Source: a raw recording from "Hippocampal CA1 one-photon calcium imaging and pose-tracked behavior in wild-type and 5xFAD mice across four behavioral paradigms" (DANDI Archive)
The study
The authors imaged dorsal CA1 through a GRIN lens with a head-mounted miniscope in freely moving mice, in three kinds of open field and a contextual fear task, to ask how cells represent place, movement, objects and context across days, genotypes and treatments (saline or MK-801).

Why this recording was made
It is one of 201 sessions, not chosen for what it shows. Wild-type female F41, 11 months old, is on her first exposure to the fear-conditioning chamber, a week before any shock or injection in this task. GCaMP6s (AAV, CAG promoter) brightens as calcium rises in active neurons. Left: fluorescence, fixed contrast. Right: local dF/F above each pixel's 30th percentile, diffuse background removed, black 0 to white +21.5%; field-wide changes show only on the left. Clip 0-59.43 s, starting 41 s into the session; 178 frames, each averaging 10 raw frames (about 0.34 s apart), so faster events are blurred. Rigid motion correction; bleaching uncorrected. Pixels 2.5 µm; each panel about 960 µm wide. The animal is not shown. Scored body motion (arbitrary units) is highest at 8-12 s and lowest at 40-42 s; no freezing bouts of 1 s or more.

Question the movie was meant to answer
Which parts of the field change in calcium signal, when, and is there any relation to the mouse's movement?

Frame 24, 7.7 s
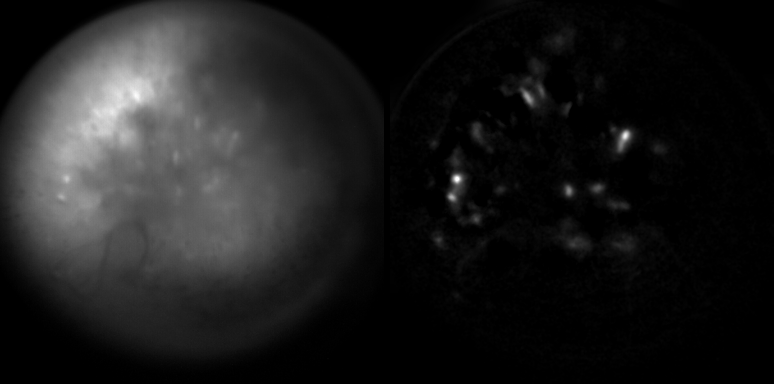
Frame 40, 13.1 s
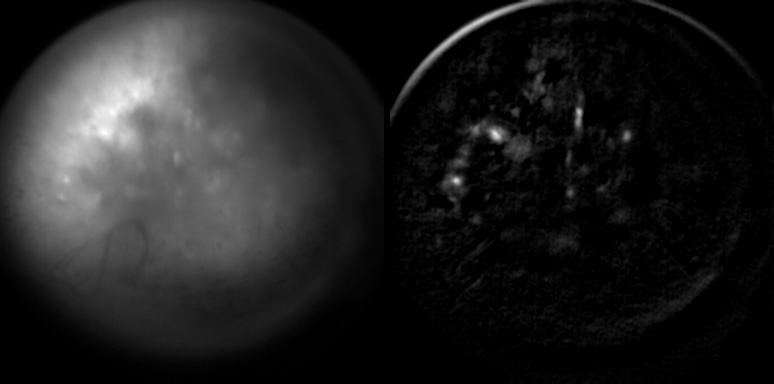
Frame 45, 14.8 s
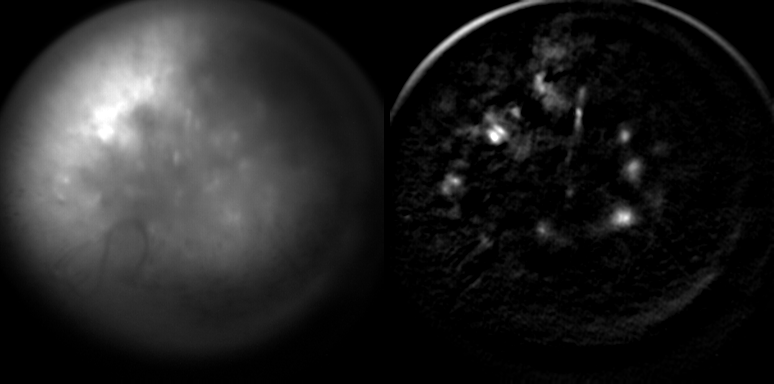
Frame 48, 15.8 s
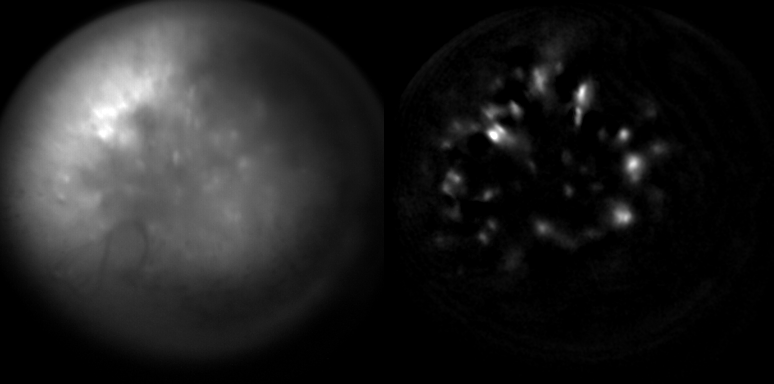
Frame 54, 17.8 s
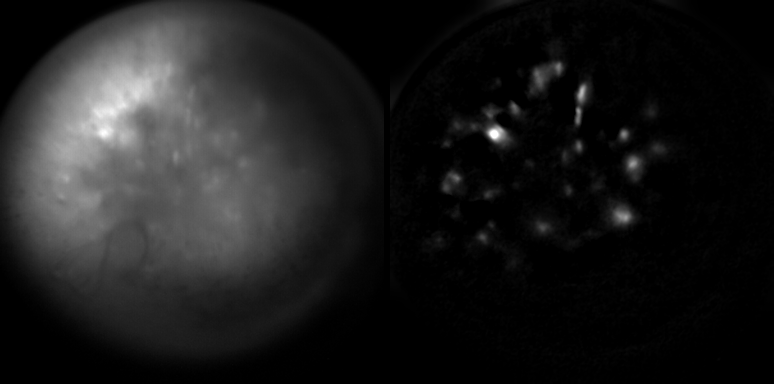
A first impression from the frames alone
A pair of neighbours and its surrounding haze recur in the same order about 50 s apart. At 5.0 s one elongated cell dominates and by 6.7-7.7 s a second, shorter source stands beside it, with haze spreading toward the middle. At 59.4 s both sources, with the same separation, and similar haze are present again, the elongated one having emerged first (58.4 s, then 59.1 s). The notes match only the first cell. The second also appears at about 33.9-38.9 s without its partner, so they are not one rigidly linked object. A local ensemble returning in order could reflect a revisited place or behaviour.

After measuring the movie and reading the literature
Two neighbouring cells overlap twice, order not fixed
Two neighbouring hippocampal cells light up together near the start and end of a one-minute clip, but one of them also fires at other times and once starts first, so a fixed repeating sequence is not shown, although a loose link between them cannot be ruled out.

The tests that would settle this, full-session extraction and alignment with position, cannot be run here. The clip holds 1,780 of 8,935 raw frames and A's two bouts, the second cut off.

The observation is half right. Two discrete sources 38 µm apart are active together at about 6-8 s and again at 59.1-59.4 s, at the same pixels within 1-2 px. Processing is unlikely to have made them: residual motion is at most 0.15 px, both appear in the raw panel, and the elongated cell A keeps rising at 58.1-58.8 s while the field dims. Averaging ten frames does hide any order finer than 0.34 s, and excerpting limits A to two bouts. Background subtraction may shape the haze.

A fixed order is not shown. B's later step follows A in 2 of 2 bouts, as the first reader saw. But B's first step does so in 0 of 2: it falls in A's frame at 3.4 s and about 2.4 s before A at 55.4 s. The 55.4 s step is secure (B +9.4, gap between cells +2.7); at 3.4 s the gap also brightens (+8.2 against +5.6). B also rises without A at 33.9 and 36.6 s.

The haze is not a signature of the pair. It rose in 9 of 10 events measured, and its pattern at 59 s resembles times with A silent (r 0.49-0.56) more than the first bout (r 0.15-0.37), although over the clip it follows A more than B (r 0.56 against 0.27).

Is the overlap more than chance? Evidence is mixed. For chance: A and B are uncorrelated (r 0.02, p 0.37), and ordered neighbour pairs are as common as shuffled in 6 of 6 movies, though that test cannot see a single pair. Against: B alone among 56 other sources steps 0.2-3.5 s after both A onsets, with shift p 0.008-0.015; wider windows give 0.04-0.31. Windows and pair were chosen after seeing the data; allowing for 13 neighbours the smallest is about 0.1. The patch around the pair looks alike at the two times (r 0.71), and even the field without the pair is at the 96th percentile, though its correlation is only -0.01. Loose shared drive therefore remains possible, at about 30%.

Seen: two cells, their steps and their overlap. Untested: cause, place, behaviour and the haze's origin. Motion at the onsets is ordinary.

Neither the record nor any paper I found reports this. The nearest opened paper, PMC3964823, already describes spatial clusters of correlated CA1 cells; PMC12933062 finds no clustering of place fields. Nothing established is left as new. The claim covers one pair in one mouse.

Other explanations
1) Loose shared input or common tuning (small ensemble): about 30%. For: B's steps near both A bouts (above); similarity within 25 px of the pair between 5-7.7 s and 58-59.4 s is 0.71, top of lagged blocks, and 0.50-0.52 (98th percentile) with A, or A and B, masked; whole field 0.09, 99th percentile, and field without the pair -0.01, 96th percentile against a null mean of -0.27. Against: correlation 0.02; each rises alone; only two A bouts; blocks overlap and are not independent; a region below the pair is at the 55th percentile.
2) Revisited place or behaviour: cannot be tested, no position or heading. Motion bins at the onsets are ordinary: 307 (67th percentile), 418 (80th), 256 (43rd), 288 (57th); the bin before 58.8 s is high at 567.
3) Fixed-order A-then-B sequence: about 5%. B's later step follows A 2 of 2 times, but its first step does so 0 of 2.
4) Motion, focus, display or averaging: under 5% for the cells. Field brightness and a rim arc rise at 57.4-58.4 s, but A keeps rising while the field mean falls from 94.3 to 90.4.
5) One object or optical bleed: contradicted by the independent rises.

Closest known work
Nearest: PMC3964823 (Modi 2014; opened at passages): two-photon, head-fixed mice; spontaneously correlated CA1 cells form spatial clusters (72 vs 107 µm), while sequence-timed cells are not clustered. Same: neighbouring CA1 co-activity. Differs: large populations, statistics, a learning task. Left as new here: nothing established; at most one unproven pair.
PMC12933062 (opened at passages): two-photon, freely moving; no evidence that neighbouring CA1 place cells share firing fields. Weighs against reading adjacency as shared place; differs in using position.
PMC6971911 (opened at passages): one-photon CA1 in a novel context; repetitive population activity in wild-type mice, reduced without Pcdhβ. Same: recurrence in a novel context; differs: whole population, synchrony, not an ordered pair.
PMC8775446 (opened at passages): place tuning on a novel track with a miniscope; no neighbour order in the passages read.
PMC12405281 (opened at passages): miniscope CA1 during fear conditioning in 5xFAD; network measures only in the passages read.
PMC12517686 (abstract opening only): synchronous CA1 ensembles in novel exploration, about 25 ms, below this movie's resolution.

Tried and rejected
Residual drift, saturation and field-wide brightening as the cause. Bleed from A into B. NMF on the display panel isolated A but merged B with a bright neighbour near (174,88), so B was fitted with its own template. The automated detector missed B's 3.4 and 59.1 s steps, so pair timing rests on the template fit; an edge-inclusive version recovers B after both A onsets. Registration to F41's later session failed. Body motion shows nothing distinctive at 2 s bins. Not run, data absent: CNMF-E on the full session, and alignment to position, heading or behaviour.

